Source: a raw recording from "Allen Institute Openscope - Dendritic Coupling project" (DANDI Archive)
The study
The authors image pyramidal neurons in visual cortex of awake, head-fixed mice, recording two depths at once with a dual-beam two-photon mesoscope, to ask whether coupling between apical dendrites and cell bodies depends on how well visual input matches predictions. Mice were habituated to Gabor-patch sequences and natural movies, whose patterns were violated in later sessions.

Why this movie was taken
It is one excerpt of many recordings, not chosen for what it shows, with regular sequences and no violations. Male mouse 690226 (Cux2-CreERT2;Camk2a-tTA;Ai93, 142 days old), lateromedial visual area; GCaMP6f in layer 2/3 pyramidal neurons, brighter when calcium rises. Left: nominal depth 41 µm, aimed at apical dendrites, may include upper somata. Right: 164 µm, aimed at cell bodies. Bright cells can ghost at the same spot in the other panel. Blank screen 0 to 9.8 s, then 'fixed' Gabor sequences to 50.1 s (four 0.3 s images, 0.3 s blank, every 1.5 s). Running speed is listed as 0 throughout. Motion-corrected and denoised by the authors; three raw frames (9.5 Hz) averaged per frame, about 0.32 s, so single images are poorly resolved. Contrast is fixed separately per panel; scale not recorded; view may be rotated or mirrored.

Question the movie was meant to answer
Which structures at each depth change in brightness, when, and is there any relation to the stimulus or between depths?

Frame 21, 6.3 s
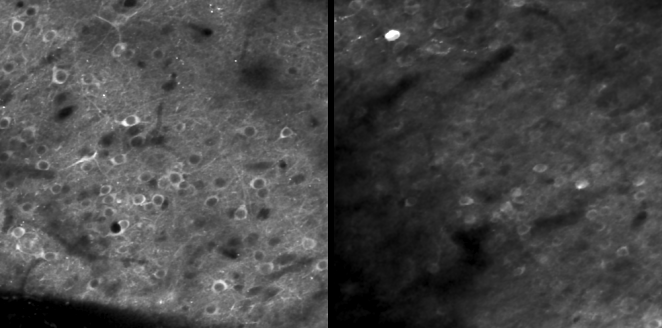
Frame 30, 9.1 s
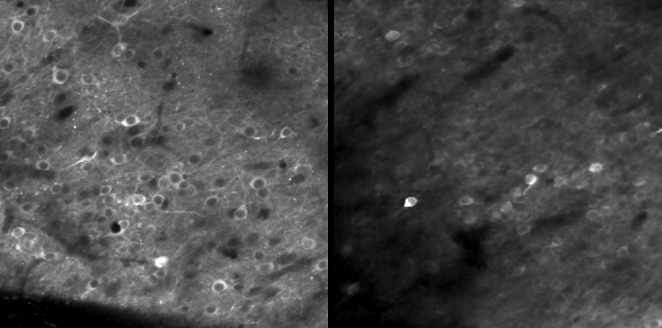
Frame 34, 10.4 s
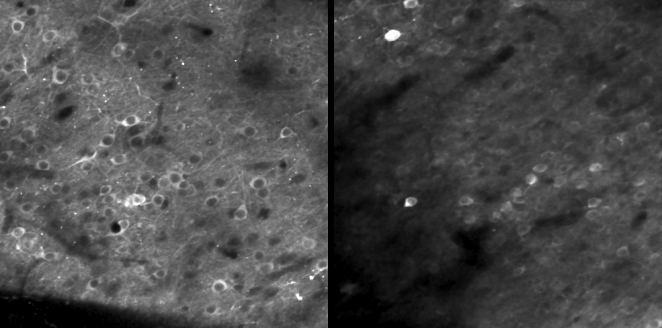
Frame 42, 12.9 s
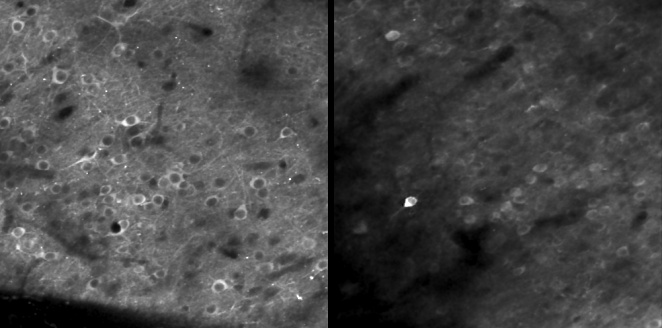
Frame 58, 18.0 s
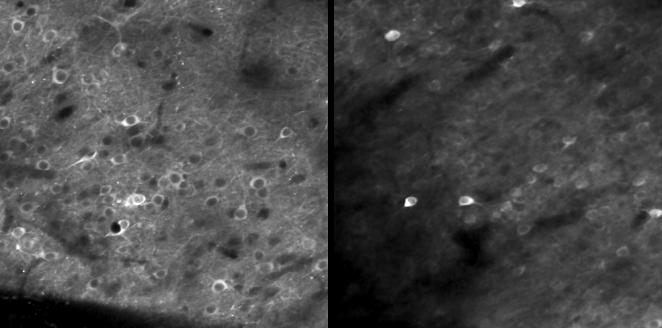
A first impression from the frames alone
Beaded string and deep puncta are active together three times across depths. Both light together at 4.4 to 4.7, 26.8 to 27.1 and 42.9 to 43.5 s, once on the blank screen. They are not at the same lateral spot, so they are not ghosts of each other. Cortical pyramidal axons have local collaterals at several depths, so one axon branching through both planes is plausible; commonly driven axons are the alternative. If it is a single axon, this is the only clear cross-depth link in the excerpt, and it is axonal rather than dendritic, so it could contaminate measures of dendrite-soma coupling.

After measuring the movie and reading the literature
One axon seen at two cortical depths
In one awake mouse's visual cortex, a string of bright dots near the surface and scattered dots about 120 micrometres deeper flash together, and the same sites do so again 7 and 21 days later, so they are most likely parts of a single branching nerve fibre, although the join between them was not imaged.

Cortical axons branch through several layers, so a two-depth recording should sometimes catch one axon twice. That is the best reading here. The tissue between the planes was not imaged, so the join is inferred.

The shallow plane holds a line of bright beads across its upper part; the deep plane holds isolated puncta elsewhere. In the second and third events, 8 of 8 deep sites and 10-11 of 11 shallow sites light. In the first, on a blank screen, most shallow sites light but only 1 of 8 deep sites is clear. The averaged traces correlate at 0.97, and they match between the large events as well (frame differences 0.84 and 0.62, both above every shift). All 8 deep sites, but none of 221 other bright deep puncta, follow the string. The two sets are not ghosts, and no shift marks the events.

Because the deep sites were found by correlation, the fair test is prediction. Two later sessions image the same tissue. I took one shallow bouton by registered position and brightness alone. On day 149, either of two boutons recovered 8 of 8 predicted deep sites above 0.7. On day 163 one bouton recovered 8 of 8; a second, picked about 3 px off its best pixel, recovered none above 0.7 (0.58-0.70), though no other deep punctum exceeded 0.7 either. In reverse, the deep set recovered 6 of 11 and 5 of 11 predicted shallow sites, against about 1% of other puncta. On day 149 the string appears as a nearly continuous beaded fibre.

Commonly driven axons remain possible, since sampling is 0.3 s and some weak shallow events lack a deep peak. They would have to be exclusive and persistent over 21 days. Averaging blurs timing for every punctum and so does not explain the selectivity.

The claim of uniqueness is wrong: a second set shares 11 of 13 shallow peaks with the deep plane, r = 0.97. It was not securely refound later.

No parent soma was found, and the fibre's origin, local or long-range, is unknown. Shared activity among boutons of one axon is known (PMC12488484; PMC6664352). No paper on this dataset was found. What is new is a single cross-plane case in one mouse. It could add apparent dendrite-soma coupling if such puncta enter the regions analysed, which I could not test. A structural stack and full-session traces would settle it.

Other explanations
1. Two or more axons driven in common; about 7%. For: 0.3 s sampling cannot separate tightly synchronised fibres; event 1 is strong at only 1 of 8 deep sites; some weak shallow events have no deep peak. Against: the same sites stay coupled in 3 of 3 sessions over 21 days while at most about 1% of other deep puncta join.
2. Dendrite of one pyramidal cell rather than axon; about 2%. Against: bead-like puncta across nearly the whole width of both planes, no matching soma or trunk in either plane.
3. Crosstalk; under 1%. Against: no constant offset, weak same-spot signal. For: two of five day-149 shallow spots gave 0.35 and 0.47 in the deep panel, well below the real puncta.
4. Motion or axial displacement; under 1%. Against: no shift; the second set in the same frames has another time course. The lower deep-plane similarity in event 3 coincides with several bright deep cells.
5. Processing; under 1% as the whole cause. Averaging three frames blurs time and raises correlations between slow signals, but does so for every punctum, and the others do not join. Denoising could smooth puncta within a plane; that the two planes were denoised separately is inferred from separate files. Shrinking cannot link distant sites. Recurrence at predicted positions in two other recordings argues against an accident of the excerpt.

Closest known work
- PMC12488484 (opened, passages), nearest: boutons on one corticostriatal axon, tracked over days, share most calcium transients, with some bouton-specific ones. Same: coactive boutons of one axon, followed over days. Differs: striatum, one plane as far as read, and axon identity from visible morphology. Its bouton-specific events could also explain the weak deep sites in event 1.
- PMC10192216 (opened, passages): same mouse line; joins spatially discontinuous segments within a plane and suggests merging r > 0.8. Differs: one plane at a time, dendrites.
- PMC6664352 (opened, passages): review; action potentials reliably evoke bouton transients, varying over 10-fold between boutons of one neuron. No cross-depth case in the passages read.
- PMC6974354 (not opened, abstract): soma-to-tuft coupling in L5 cells; dendritic, not axonal.
- PMC5676815 (not opened, abstract): reconstructed axonal trees in cat; anatomy only.
What is left as new: one cross-plane case, in a paired dendrite-soma recording, re-identified over 21 days.

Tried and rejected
- Ghosting, lateral motion and focus change: tested, rejected.
- Parent soma: no match at soma scale in either plane; the day-149 candidate was rejected.
- High-pass r of 0.89 outside events: discarded, because filtering leaks the large events.
- First recapture test, with shallow sites picked by brightness within 4 px: failed within the shallow plane (median r 0.03 and 0.04; cross-plane 0.15 and 0.02), because neighbouring puncta were picked. My next test used day-163 shallow seeds partly picked from the deep signal, so it was circular; replaced by a check.
- One deep site, (200,16), picked by brightness on day 163 gave r = -0.09; a nearby pixel, (199,21), gave 0.90 with the deep seed.
- Second set later: three deep puncta still correlate at about 0.87 on day 149; of 5 predicted shallow sites 2 exceed 0.7 (0.93, 0.78), but that seed's maps are noisy. Position test at chance on day 149 (0.28 against 0.29) and not above the random maximum on day 163.
- Locking to the 1.5 s sequence: scattered phases, too few events.
- Two-event clusters also appear in shifted nulls and were not counted.

